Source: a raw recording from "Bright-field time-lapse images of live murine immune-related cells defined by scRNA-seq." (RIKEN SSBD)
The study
The depositors filmed single live mouse cells, then isolated each with an automated cell picker and profiled it by single-cell RNA sequencing, which gave its type. One set covers three cell lines (T cell, leukemia, hematopoietic progenitor), apparently imaged as a mixture (inferred from the file name); the other covers primary blood CD4+ T, CD8+ T and B cells.

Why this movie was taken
It is one recording of many in a collection pairing label-free images of single cells with a sequencing-defined type; it was not chosen for any event. The target cell was assigned to the T cell line; any other cell in view is of unknown type. Greyscale transmitted light, Nikon Ti2-E, 20x objective, one focal plane; brightness is optical contrast and depends on focus, not a reporter. 30 frames, 1 min apart, 0 to 29 min. No treatment, stimulus or control is recorded; medium, temperature and substrate are unknown. The field is a 32 x 32 µm crop, enlarged 4x (0.08 µm per pixel as shown, from 0.32), with fixed contrast and no dropped or averaged frames. It appears re-centred on the cell in each frame (inferred), so travel cannot be read from position, and surroundings may shift because the crop moves.

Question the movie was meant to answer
What do the shape, outline, internal texture and surroundings of a live T-line cell look like over half an hour, and do they change?

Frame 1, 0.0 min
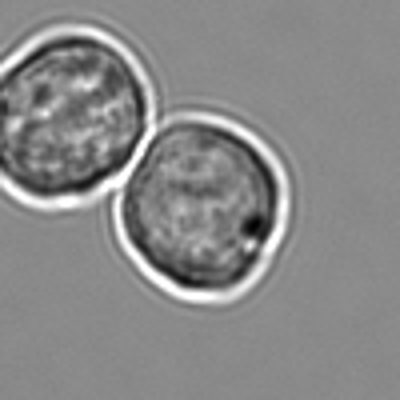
The subject is a living mouse T-line cell, a lymphocyte that grows in suspension. In such cells a large nucleus usually fills most of the volume, leaving a thin cytoplasmic rim for mitochondria, vesicles and Golgi. A contractile actomyosin cortex under the membrane holds the cell round, and local changes in that cortex allow blebbing, ruffling or polarising into a crawling shape. No stimulus is recorded, so the movie probes baseline behaviour: whether outline, interior and contacts change over half an hour in a cell whose identity was later read from its RNA.

At the start the cell is rounded, about 12–13 µm across, with a smooth, unbroken edge and no leading lamella, uropod or blebs. That fits a resting, unpolarised cell with an intact membrane, though one frame cannot prove viability. Its interior is finely mottled, and the nuclear boundary cannot be traced with confidence. One compact, strongly refracting body lies at the periphery, away from the neighbour; it could be a lipid droplet, vacuole or dense granule, or debris on the surface. The cell abuts a neighbour of unknown type with coarser internal texture, and its side there is slightly flattened. This may be adhesion, simple crowding or a recent division; the frame cannot separate them.

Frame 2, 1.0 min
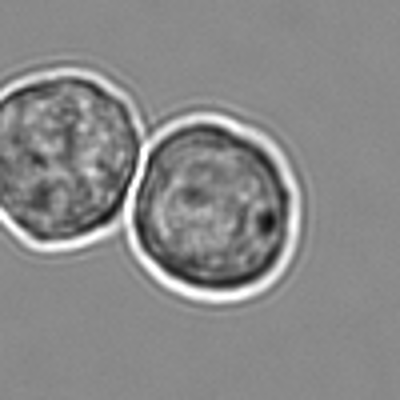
The two cells stay in contact but shift around each other: the neighbour has swung roughly 15–20° around the T-line cell's margin. The refractile body in the T-line cell turned only a few degrees the same way, so the pair did not simply rotate as one rigid unit. The contact probably slides or rolls, as expected of loosely held suspension cells. Drift in the medium or active cortical movement could drive this, and neither is excluded. A persisting contact makes chance crowding somewhat less likely but doesn't establish adhesion or sisterhood.

The T-line cell keeps its size and rounded form, with only a shallow dent on its free upper margin, perhaps a minor cortical fluctuation; no bleb or lamella forms. The refractile body remains peripheral but loses its bright companion, fitting a small tilt or focus change. A curved inner boundary near the contact side may mark the nuclear edge. The neighbour's coarse texture has become finer, through organelle movement, rolling or refocusing.

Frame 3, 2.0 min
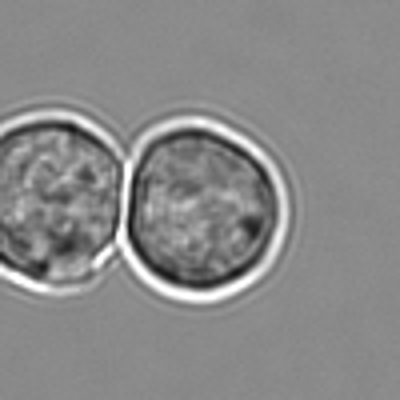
The two cells now press together along a straighter contact, about 6 µm long, and their centres draw slightly closer, while the neighbour has swung roughly another 15° around the T-line cell. The refractile body in the T-line cell hardly changes its bearing, so the neighbour seems to roll or slide over a cell that turns little in this plane. A contact that flattens yet still moves suggests weak, dynamic adhesion between deformable cortices, though crowding or a changed viewing angle could look similar.

The neighbour's lower margin near the contact bulges, and its dark rim is interrupted there. This is probably a small bleb, in which membrane lifts from weakened cortex, or a thin ruffle; one frame cannot separate them. The T-line cell shows no such protrusion: its shallow dent has smoothed into a gently flattened flank, supporting a transient cortical fluctuation. Its refractile body looks broader and more angular, consistent with tilt or refocusing. The curved inner boundary has faded, so its earlier reading as a nuclear edge is weaker.

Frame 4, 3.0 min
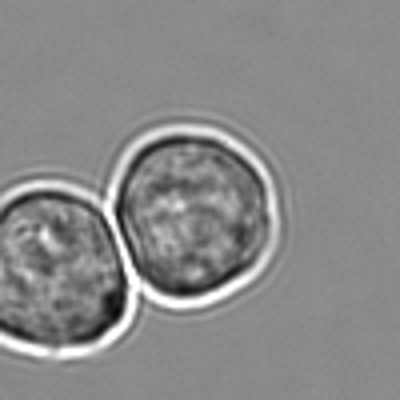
The neighbour keeps rolling around the T-line cell, swinging roughly another 25° in the same direction as before, while the flat contact tilts with it and stays about 6–7 µm long. The neighbour's internal texture turns about 50° in the same sense, roughly twice its advance, as expected of a cell of similar size rolling over a nearly still partner. The T-line cell's refractile body keeps nearly the same bearing, so that cell still turns little in this plane. A contact that relocates without shrinking suggests adhesion that is continually broken and remade, although flow pushing two deformable cells together remains possible.

The neighbour's bulge beside the contact has gone, and a continuous rim with a thick dark patch now lies there. A turn this large would carry the bulged margin toward the contact and bring the dark granules that lay beside it to this place, so rolling may explain the change. A small bleb retracting as actomyosin rebuilds beneath the membrane remains possible.

The T-line cell flattens along its lower free flank, probably through a local change in cortical tension, without blebbing or polarising. Its refractile body is fainter and more diffuse, which tilt or focus could explain.

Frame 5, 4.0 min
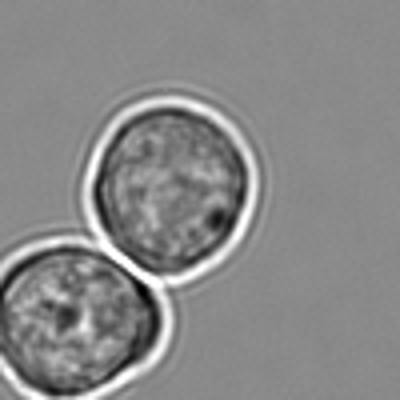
The neighbour makes its largest move so far, travelling about 30–35° further around the T-line cell in one minute, and the contact begins to loosen: it shrinks from about 6 to 5 µm, and the cell centres move nearly 1 µm farther apart. The T-line cell's peripheral body shifts only about 10°, in the opposite sense, so the two cells are not turning as a rigid doublet. The neighbour's thick dark rim patch remains beside the lower end of the contact, and its internal texture turns by about 30°, matching its advance. It therefore keeps much the same face against its partner, which fits sliding here rather than the rolling of the previous minute. Bonds that break and reform between deformable cortices could allow this; active cortical movement or flow might drive it.

The T-line cell narrows slightly toward the contact, but shows no bleb, lamella or uropod. Its peripheral body is compact and sharply dark again, so the fading at 3 min was probably tilt or focus, not breakdown. The neighbour forms a rounded shoulder beside the contact with a shallow dip behind it, perhaps uneven cortical tension.

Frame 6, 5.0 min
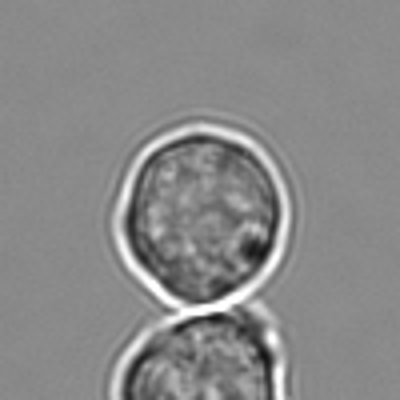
The neighbour moves about another 35° around the T-line cell, still in the same direction, while the T-line cell's peripheral body keeps almost the same bearing. This is again translation across a nearly non-rotating partner. The contact shrinks further, from about 5 to 4 µm, and the cell centres move almost another 1 µm apart, so the loosening that began a minute earlier continues, as if bonds are lost behind faster than they form ahead.

The neighbour raises an irregular, broken-rimmed protrusion beside the contact, on the side toward which it is moving. Its brief bulge at 2 min was also on that leading side, so active crawling, with actin-driven ruffling or blebbing at the front, becomes more plausible than passive drift. One focal plane cannot settle this.

The T-line cell now tapers to a blunt point at the contact. Tension through the contact could draw it out, but the flank just vacated stays straight beside one already flattened, so slow cortical recovery may suffice. It forms no protrusion of its own.

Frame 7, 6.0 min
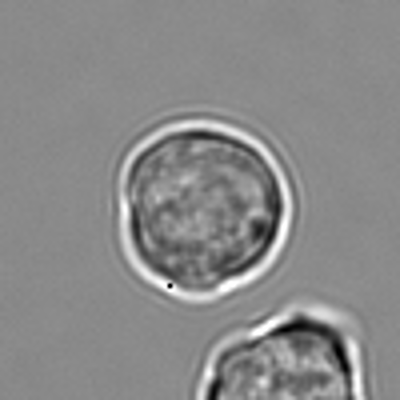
The two cells come apart: the edges of the T-line cell and its neighbour now lie about 5 µm apart, with no visible tether. The contact had already narrowed at 4 and 5 min, so their adhesion was probably weak and reversible. The clean gap argues against a persisting cytokinetic bridge, though it does not exclude sisters that had already separated. The neighbour has shifted further in its earlier direction and is angular, with an uneven, blurred protrusion along the shoulder nearest the T-line cell, more to the side of its path than ahead of it. Crawling may still be pulling it away, but the protrusion does not mark a clear front and flow remains possible.

Freed of its partner, the T-line cell loses its taper and rounds up within the minute, which weakens my slow-recovery explanation and favours deformation maintained by the contact. A smooth bulge about 4 µm wide remains near the former contact, where the dark inner rim is faint. It could be a shallow bleb over locally weakened cortex or a residual contact shape. The peripheral body shifts by roughly 10°, consistent with slight turning on release.

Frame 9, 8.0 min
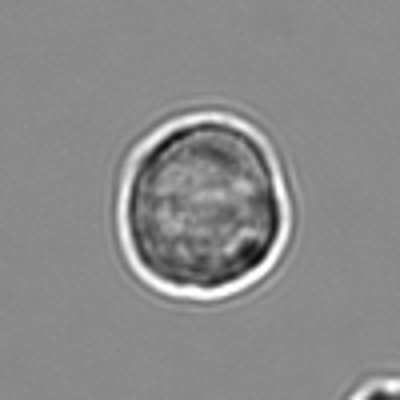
The two cells keep separating: the gap between their edges widens from about 5 to 6 µm by 7 min, then to roughly 13 µm by 8 min, leaving only the neighbour's edge in view. At 7 min the neighbour has a rounder outline, but a creased bulge persists on one shoulder. That bulge lies to the side of the neighbour's apparent path rather than at its front, so it is weak evidence for crawling. Some 7 µm in a minute is within the speeds of motile T cells, which average more than 10 µm/min in lymph nodes (PMC4865483), but flow, or movement of the T-line cell itself, could contribute.

Now free, the T-line cell turns within the plane. Its peripheral body swings about 20°, mostly in the first minute, and the interior mottling and the shallow indentations in its outline shift in the same sense. This suggests whole-cell rotation rather than transport of one organelle, perhaps driven by weak flow or uneven cortical tension. The basal bulge flattens to a faint notch, more consistent with a relaxing contact shape than a growing bleb. The cell stays slightly elongated without protrusions. The body looks larger and darker against the rim, which tilt could explain.

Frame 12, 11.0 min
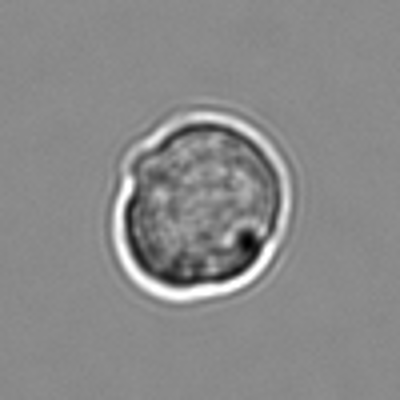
The T-line cell, now alone as its neighbour leaves view by 9 min, keeps reshaping its surface, with sharp local deformations. At 9 min a notch cuts into the flank above the peripheral body, setting off a broad, low cap at the top. By 10 min that notch has smoothed into an angular outline. At 11 min a bulge about 3.5 µm wide, pinched between two notches, rises on the opposite flank. The peripheral body shifts only about 10°, so these are separate deformations rather than one feature carried round by rotation. The outline moves by about 0.2–0.3 µm per minute on average, little more than while the cells were touching, so release did not plainly switch this activity on.

The new bulge has a thin, pale inner rim, fitting a small bleb: actomyosin contraction raises internal pressure, and membrane lifts where the cortex is weak. A ruffle seen in this focal plane remains possible. The 9 min cap's recovery within a minute fits cortical repair. The cell neither shrinks obviously nor keeps one front, so neither death nor stable polarity is indicated. This spontaneous activity means earlier dents and the taper need not have come solely from contact.

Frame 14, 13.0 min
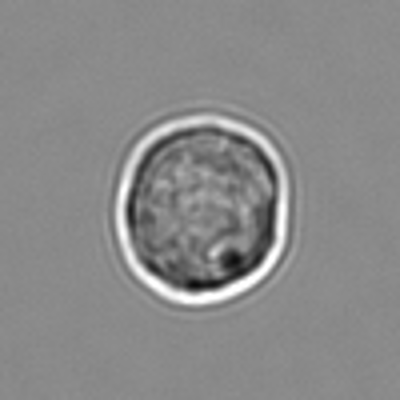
The T-line cell takes back its small bulge and restores a nearly smooth surface over two minutes. By 12 min the pinching notches have flattened into an angular shoulder with a short break in the rim, and by 13 min the rim there is continuous. Retraction on this timescale fits a bleb: in other cells, blebs expand over 10–30 s, then cortex re-forms beneath the membrane and is pulled in over 1–2 min, probably by myosin (PMC4632591). A ruffle folding back or turning out of focus remains possible.

Recovery does not leave the cell perfectly round. A straight stretch on the peripheral body's flank at 12 min gives way to a flattened side above it by 13 min, so cortical tension probably still varies locally.

The peripheral body barely moves until 12 min, then swings about 25° along the margin at nearly constant depth. The interior mottling turns the same way, by roughly 10–20°, so the contents probably turn together rather than one organelle moving alone. The flattened side does not follow, so rigid whole-cell rotation is not established; contents turning inside a cortex that reshapes separately fits better. The cell keeps its size and shows no lasting front.

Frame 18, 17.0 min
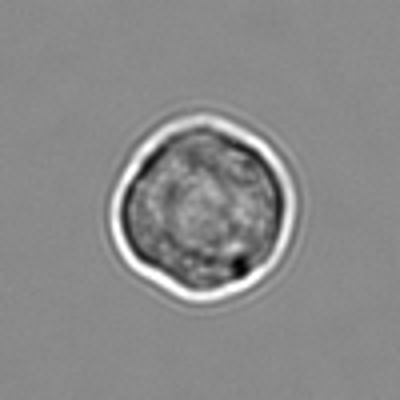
The T-line cell now reshapes almost continuously, squeezing different sectors in turn. By 14 min its free side juts into a shoulder above the peripheral body. At 15 min the cell tapers away from that body, then a notch opens in the flank opposite the shoulder, deepens at 16 min and relaxes to a straight edge by 17 min, while the shoulder rounds off. The pole beside the body then becomes a low cap, indented most clearly on its far flank. Because this cap is broad and contains small granules, uneven actomyosin contraction is likelier than a fresh bleb, which usually starts free of organelles.

The peripheral body rocks about 10° one way, then back, so its earlier swing was not steady rotation. Smaller refractile granules beside it favour a vesicle- or lipid-rich pocket of cytoplasm over lone surface debris, without identifying it. The cell keeps its size and settles on no lasting front, consistent with a live but unpolarised cortex.

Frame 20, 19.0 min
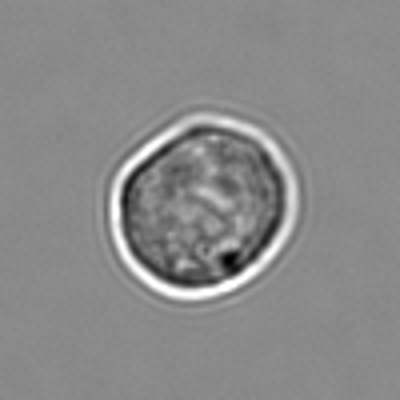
The T-line cell keeps squeezing one sector as another relaxes. By 18 min its low cap beside the peripheral body has broadened and its flanking indentation is shallow; by 19 min that pole is smoothly rounded. The granules stay inside throughout, so the cap was probably a shape change of the whole cortex, not a bleb. Meanwhile the flank across the cell, straight at 17 min after its earlier notch, indents again at 18 min and opens into a straight edge about 6 µm long by 19 min. This return to much the same sector hints at a locally more contractile or weaker patch of cortex, though chance is possible.

The peripheral body shifts only a few degrees, so rotation explains little of this. It now sits just inside a continuous rim, further favouring an intracellular structure. A pale bar edged by dark curves appears near the cell centre, perhaps a nuclear fold or overlying organelles, though a focus change could also reveal it. No lasting front forms.

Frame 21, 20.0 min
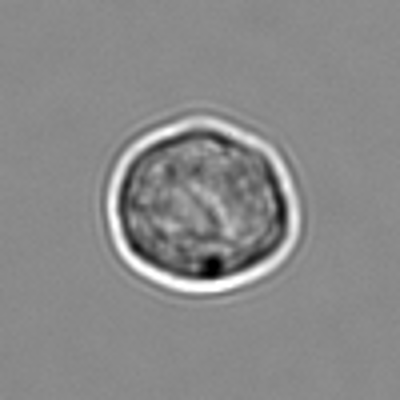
The T-line cell again appears to turn its contents as a unit while making its largest one-minute shape change so far. The peripheral body swings about 20° along the margin, and the central pale bar with its parallel dark line tilts by a similar 20–25° in the same sense. Two structures at such different depths moving together favour rotation of the cell, or of its nucleus and cytoplasm inside the cortex, over transport of one organelle. Uneven cortical flow or weak fluid drag could supply the torque. The bar's persistence, now nearer 5 µm than 3 µm long, weakens the idea that it was only a focus effect; a nuclear fold or groove is likelier, though unproven.

The outline does not simply follow. The cell shortens between the body's pole and the opposite side and widens across, so its long axis swings by roughly 45°, about twice the turn of its contents. The straight edge tilts but shortens, and a new shallow indentation opens beyond it while the flank next to that flattens, leaving a low peak between the two. Local contraction probably continues during the turn, with no bleb or lasting front.

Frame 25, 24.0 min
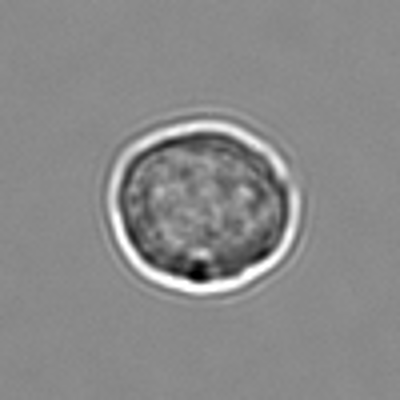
The T-line cell settles into an oblong shape while contractile tension keeps shifting around its cortex. It is longest at 21 min, about 14 by 11.5 µm, and stays elongated along much the same axis through 24 min, with the peripheral body on one long side. Neither end forms a lamella or uropod, so this is a sustained two-sided deformation rather than a front. Finer changes ride on it. The low peak rounds off by 21 min, while the rim beside the peripheral body fades into a small point that seals to an angular corner by 22 min. Meanwhile the opposite side dents beside a broad shoulder, flattens at 23 min and rounds by 24 min, when a new narrow rim break opens on another flank. Changes lasting a minute or two fit local actomyosin contraction and relaxation. The rim breaks could be tiny blebs or ruffles, or membrane leaving focus.

The peripheral body drifts on by roughly 10–15° in the same sense as at 20 min, so the turn slows rather than reverses. A smaller ring-edged granule stands out beside it at 22 min and blurs afterwards, again favouring a cluster of vesicles or lipid droplets. The central bar shrinks by 21 min and is lost by 22 min, weakening my reading of a stable nuclear fold; tilt, refocusing or nuclear reshaping could explain it. Cell size holds, with no sign of lysis.

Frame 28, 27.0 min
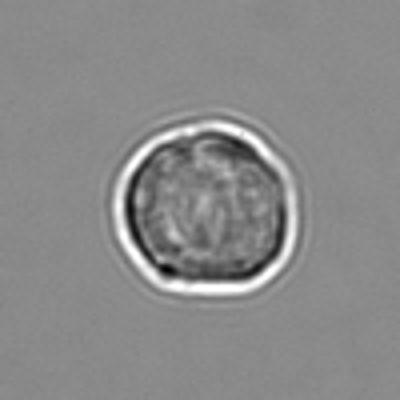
The T-line cell keeps shifting contraction from sector to sector, gives up its oblong shape, and raises a low cap at the pole roughly opposite its peripheral body. The rim break seen at 24 min seals by 25 min, while a dent opens nearby and another forms beside the body. The dent away from the body relaxes into a straight flank by 26 min, when the cell still measures about 14 by 12 µm. By 27 min it has rounded to about 13 by 12 µm, and the edge next to the body lies flat over about 6 µm. The cap, about 6–7 µm wide, lies between a small rim notch and a shallow dent. Its smooth, dark crescent and pale inner arc fit membrane lifting off the cortex as a shallow bleb; a ruffle or fold is also possible.

The peripheral body swings about 25–30° along the margin, mostly after 25 min, and the outline does not follow rigidly. Central parallel streaks reappear at 27 min, modestly reviving the nuclear-fold reading, though tilt or focus could create them and they do not establish mitosis. The rounding comes without visible lysis or a lasting front.

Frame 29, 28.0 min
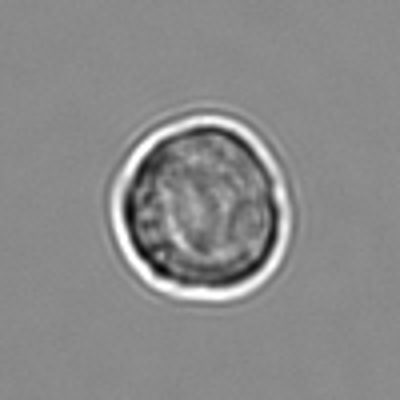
The T-line cell resolves its low cap within a minute as contraction shifts to neighbouring sectors. The notch beside the cap closes, its dark crescent thins into a continuous rim, and the cap's far flank straightens over about 5 µm, ending in a small new indentation. This fits a shallow bleb being pulled in by rebuilt actomyosin, though a fold relaxing would look similar. Meanwhile the flattened edge beside the peripheral body bows outward, probably as tension there eases.

The peripheral body keeps almost the same bearing, so rotation in the plane explains little of this reshaping. Inside, a pale arc now sweeps along the body's side of the cell, separating a fairly smooth centre from a granular crescent about 2–3 µm wide. This is the best candidate yet for a nuclear edge, with vesicles or other organelles packed between nucleus and membrane, but refocusing could have revealed it. The ring-edged granule is again distinct beside the body, supporting an organelle cluster.

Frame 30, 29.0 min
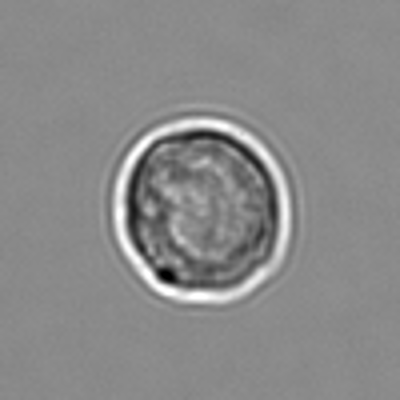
The T-line cell ends the recording still moving contraction around its cortex. The dent and straight flank left at 28 min round out, and a new notch opens about 50–60° away, on the side nearer the peripheral body. That body shifts only a few degrees, so this is probably a fresh local deformation rather than the old dent carried round by rotation. Between the notch and the body the rim becomes thin and pale over roughly 7 µm, perhaps a shallow membrane lift or fold, though tilt could also weaken it.

The pale arc persists between the smoother centre and the granular crescent, strengthening the nuclear-edge reading. The body is again compact and very dark, so its changing look still fits tilt or focus better than growth or breakdown.

Over 29 minutes the cell loses its neighbour yet keeps its size and an unbroken body. Its fine outline changes every minute or two and it stays oblong from 20 to 26 min, but it forms no lasting front: an unpolarised, probably live lymphocyte with an active cortex.

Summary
A T-line lymphocyte in suspension balances internal pressure against a contractile actomyosin cortex. Here the cell first touches a neighbour of unknown type. From 0 to 5 min the neighbour travels around it, rolling between 2 and 3 min and sliding between 3 and 4 min, while the T-line cell turns little. Their flat contact is about 6–7 µm until 3 min, then shrinks to about 5 and 4 µm. The cells part by 6 min, with no visible tether, and the neighbour has left by 9 min. Weak, reversible adhesion is likely; crawling by the neighbour is possible, but its protrusions do not mark a clear front and flow is not excluded.

Alone, the T-line cell keeps reshaping: a pinched bulge at 11 min is gone by 13 min, broad caps, dents and flattened sides come and go from 14 to 26 min, and a low cap at 27 min resolves by 28 min. One change lasts longer: the cell turns oblong at 20 min, reaches about 14 by 11.5 µm, keeps much the same axis until 26 min and then rounds. Local contraction and small blebs probably cause this; actin and myosin were not imaged. Equivalent diameter stays at 12.5–13.1 µm, and no lasting front or lysis appears.

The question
The movie answers this partly. It clearly shows an intact, mostly rounded cell with a finely mottled interior, one persistent dark peripheral body and an outline that changes within a minute or two, plus one oblong spell of several minutes, without net change in size. Its surroundings change from paired (0–5 min) to separated (6 min) to empty (from 9 min). Internal changes are less certain, because one focal plane cannot separate organelle movement from tilt or refocusing; the nuclear-edge candidate is best at 28–29 min. Travel cannot be read in the re-centred crop, and viability is inferred. Three other T-line cells in the collection, alone throughout, also reshape without shrinking away, so the activity is not peculiar to this cell.

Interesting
1. The peripheral body moves by about 100° around the margin over the movie, mostly after 11 min, despite rocking. In its clearest steps (6–7, 12–13 and 19–20 min) the interior mottling turns with it, and at the last two the outline does not follow, so the contents may turn within the cortex. Moderate confidence that contents turn in those steps, low in the cause and in the later drift. Test with labelled nucleus, membrane and lipid in 3D, with flow controlled.

2. The body stays near the edge, often beside smaller granules. It could be a lipid droplet or vesicle cluster tied to the cortex or centrosome, or a particle on the surface. Moderate confidence that it is internal, low in its identity. Test with lipid, lysosome and centrosome markers.

3. The cell deforms repeatedly without polarising, and its outline moves about as much per minute before separation as after (near 0.2 µm). The three solitary T-line cells move as much or more (0.25–0.5 µm), whereas two leukemia cells move less (about 0.1 µm). This favours baseline cortical activity of the line over a response to detachment; an effect of imaging is not excluded. Moderate confidence, from few cells. Test with more cells, myosin inhibition, F-actin imaging and varied light dose.

